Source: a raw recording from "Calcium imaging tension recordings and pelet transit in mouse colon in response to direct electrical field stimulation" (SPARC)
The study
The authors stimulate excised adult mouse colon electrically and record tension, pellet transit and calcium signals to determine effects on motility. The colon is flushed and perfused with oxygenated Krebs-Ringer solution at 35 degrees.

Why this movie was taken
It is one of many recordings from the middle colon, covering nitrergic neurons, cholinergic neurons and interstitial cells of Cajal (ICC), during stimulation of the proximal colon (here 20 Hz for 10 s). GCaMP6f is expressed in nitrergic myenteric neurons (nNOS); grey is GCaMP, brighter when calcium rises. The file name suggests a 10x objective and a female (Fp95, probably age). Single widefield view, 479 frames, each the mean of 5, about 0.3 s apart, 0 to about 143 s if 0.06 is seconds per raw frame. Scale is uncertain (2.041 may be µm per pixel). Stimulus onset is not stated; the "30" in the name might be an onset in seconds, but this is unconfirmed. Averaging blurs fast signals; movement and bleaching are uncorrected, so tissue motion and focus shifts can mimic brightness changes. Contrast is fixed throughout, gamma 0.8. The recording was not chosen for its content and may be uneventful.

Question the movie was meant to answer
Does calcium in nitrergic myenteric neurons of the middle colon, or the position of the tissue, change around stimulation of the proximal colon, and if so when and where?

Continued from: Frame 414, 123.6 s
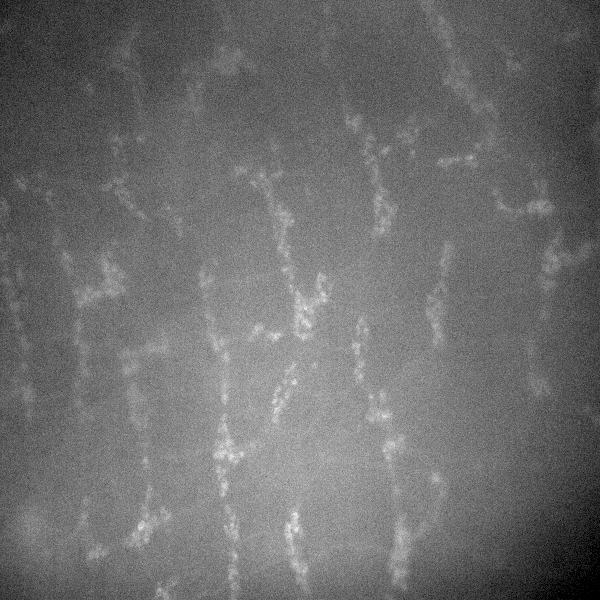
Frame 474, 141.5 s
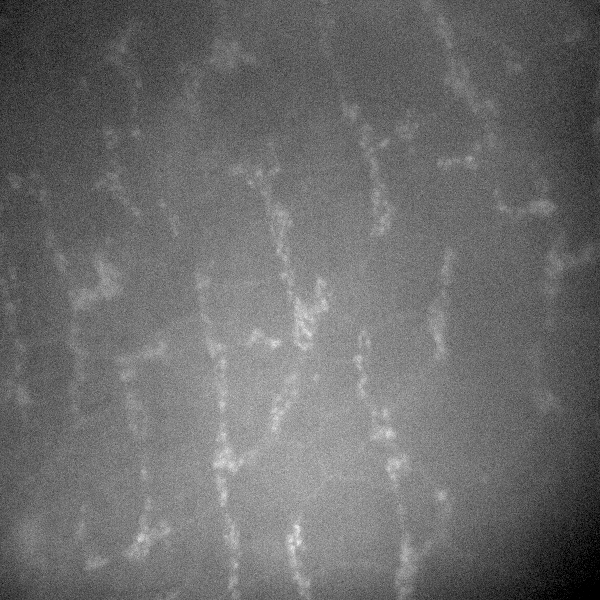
The gut wall keeps pulsing while its nitrergic neurons give no synchronous response, and the circular muscle ends slightly more relaxed than it began. The lower ganglia rise at about 126 s while the central ganglion moves less along the chain axis, so the stretch between them shortens by roughly 7% and recovers by 129.5 s. Similar swings in the same direction follow near 131 and 136 s, about 5 s apart, suiting repeated weak local contractions with a myogenic rhythm. By 141.5 s the lower ganglia lie further down and the upper right-of-centre ones slightly higher, leaving that chain about 10% longer. The long chain left of centre changes less, so relaxation or passive stretch is again local.

The clearest neuronal event is in the short lower central chain, where one cell flares at about 130 to 132 s, during one of these shortenings, and has faded by 133 s. It is bright even while neighbouring chains are smeared, so firing is likelier than focus. Most other cell bodies blur at 126.5 s and separate again as the wall returns, so focus explains their dimming. The lower tip cell of the oblique ganglion stands out at 138.5 s and fades by 141.5 s, possibly another brief burst, but its neighbours sharpen too. The pulsing therefore continues without any visible network-wide nitrergic burst like that from 36 to 49 s.

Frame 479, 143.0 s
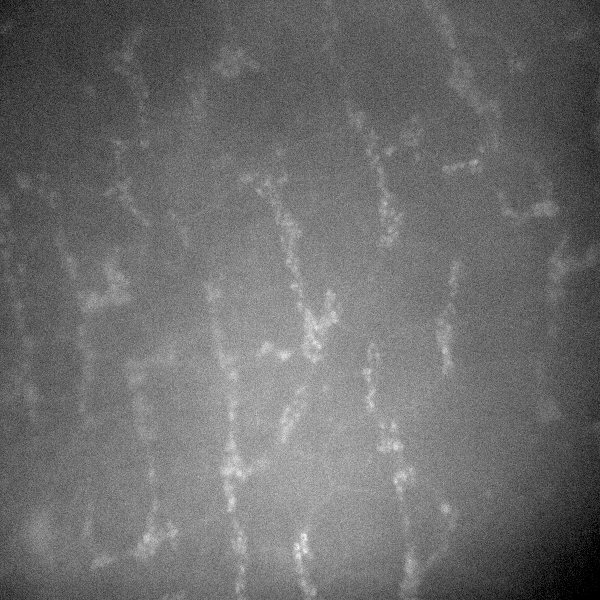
The gut wall is swaying once more as the recording ends, and its nitrergic neurons give no new calcium response. The central and lower ganglia drift steadily down and rightward together, so the central chains change length by only a few percent at most. The far-left ganglia slide mainly sideways and the upper right-hand ones hardly move. This shear suits uneven muscle pull from outside the view, or tube displacement, better than local circular contraction. Cells in the upper right-of-centre ganglion become separable while the left-hand side branch blurs, so tilt through focus explains these differences.

Over the whole recording, nitrergic calcium rose across the network once, from about 36.5 s to 49 s; otherwise only scattered cells appeared to fire. Other recordings of the same protocol rise and fall at the same two moments, so this response is very probably driven by the stimulus train. The wall mostly lengthened early in the response, and the largest contraction began just after calcium fell, ran from about 50 to 60 s and had released by about 75 s. That order fits evoked inhibition followed by an off-contraction, though nothing here shows that nitric oxide caused either. Later pulses about every 5 s, without another network burst, suggest that ongoing motility, probably myogenic, needs no synchronous nitrergic firing.

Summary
Nitrergic neurons form chains of myenteric ganglia linked by nerve strands. From other work, most are inhibitory motor neurons whose calcium rise activates nNOS, and the resulting nitric oxide relaxes muscle.

Up to 36 s, most neurons stayed near resting calcium while the wall shifted and shortened weakly; a few single cells fired, most clearly at about 24 s. From 36.5 s cells in nearly every chain and the strands between them brightened together, peaking at about 40 s. The central and right-hand chains stopped shortening within about a second of that rise and lengthened by 7 to 9% by 42.2 s. Signal then eased to a plateau at roughly a third of the peak rise, held until 48.7 s, and fell within about a second and a half. The wall was pulled back and forth from about 44 s and slid sideways as calcium fell. Between 50 and 60 s the central and right-hand chains shortened by about a quarter, probably through circular muscle contraction, and re-lengthened by about 75 s. Brief shortenings of up to about 13% then recurred about every 5 s, with an occasional gap, with only scattered single-cell firing.

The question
Yes, on both counts. Nitrergic calcium rises across the whole field from about 36.5 to 49 s: the 42.2 s frame, compared with 0.0 s, shows bright cell bodies and strands that focus alone cannot explain. Tissue position changes most after calcium falls: 53.6 s shows the sideways slide and shortened chains, and 87.7 s shows their recovery. The shortening is strongest in the central and right-hand chains.

The link to stimulation is strong though indirect. Onset is unmarked, but four other recordings with the same train, from nitrergic and cholinergic neurons, rise and fall at the same two moments and move vigorously just after the fall. If raw frames were 0.05 s apart instead of 0.06 s, the response would start at about 30 s and last about 10 s, as the file name states. Times here may therefore be about 20% too long. What remains open is cause: there is no unstimulated control and no drug, so relaxation during the response fits nitric oxide, and contraction after it fits rebound or released excitation, without proving either.

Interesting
1. Strands running between chains light up with the ganglia, among the first structures to brighten. They may carry the activity along the gut through nitrergic axons. I am confident they brighten, but unsure they conduct the response. Faster imaging could show direction; hexamethonium would test nicotinic relays, and tetrodotoxin would test the need for nerve spikes.

2. Neurons respond unequally: the paired cells in the central cross-linking ganglion stay bright to at least 48.5 s, while others respond weakly. They could be distinct classes, such as interneurons and motor neurons. Unequal brightness is fairly certain at 42.2 s, though focus contributes; class is a guess. Repeated trials with motion-corrected traces and later immunostaining would test it.

3. The large contraction starts as the evoked calcium ends, not while it lasts, and the later pulses recur about every 5 s without a network burst. In other work, submucosal ICC of mouse colon pace muscle at about 15 cycles a minute (PMC7806270), close to this rate if the clock is corrected. I am confident of the timing, moderately sure it is an off-response, and unsure of the pacemaker. Varying train length, with nNOS inhibition, atropine and tetrodotoxin, and simultaneous ICC imaging, would test this.

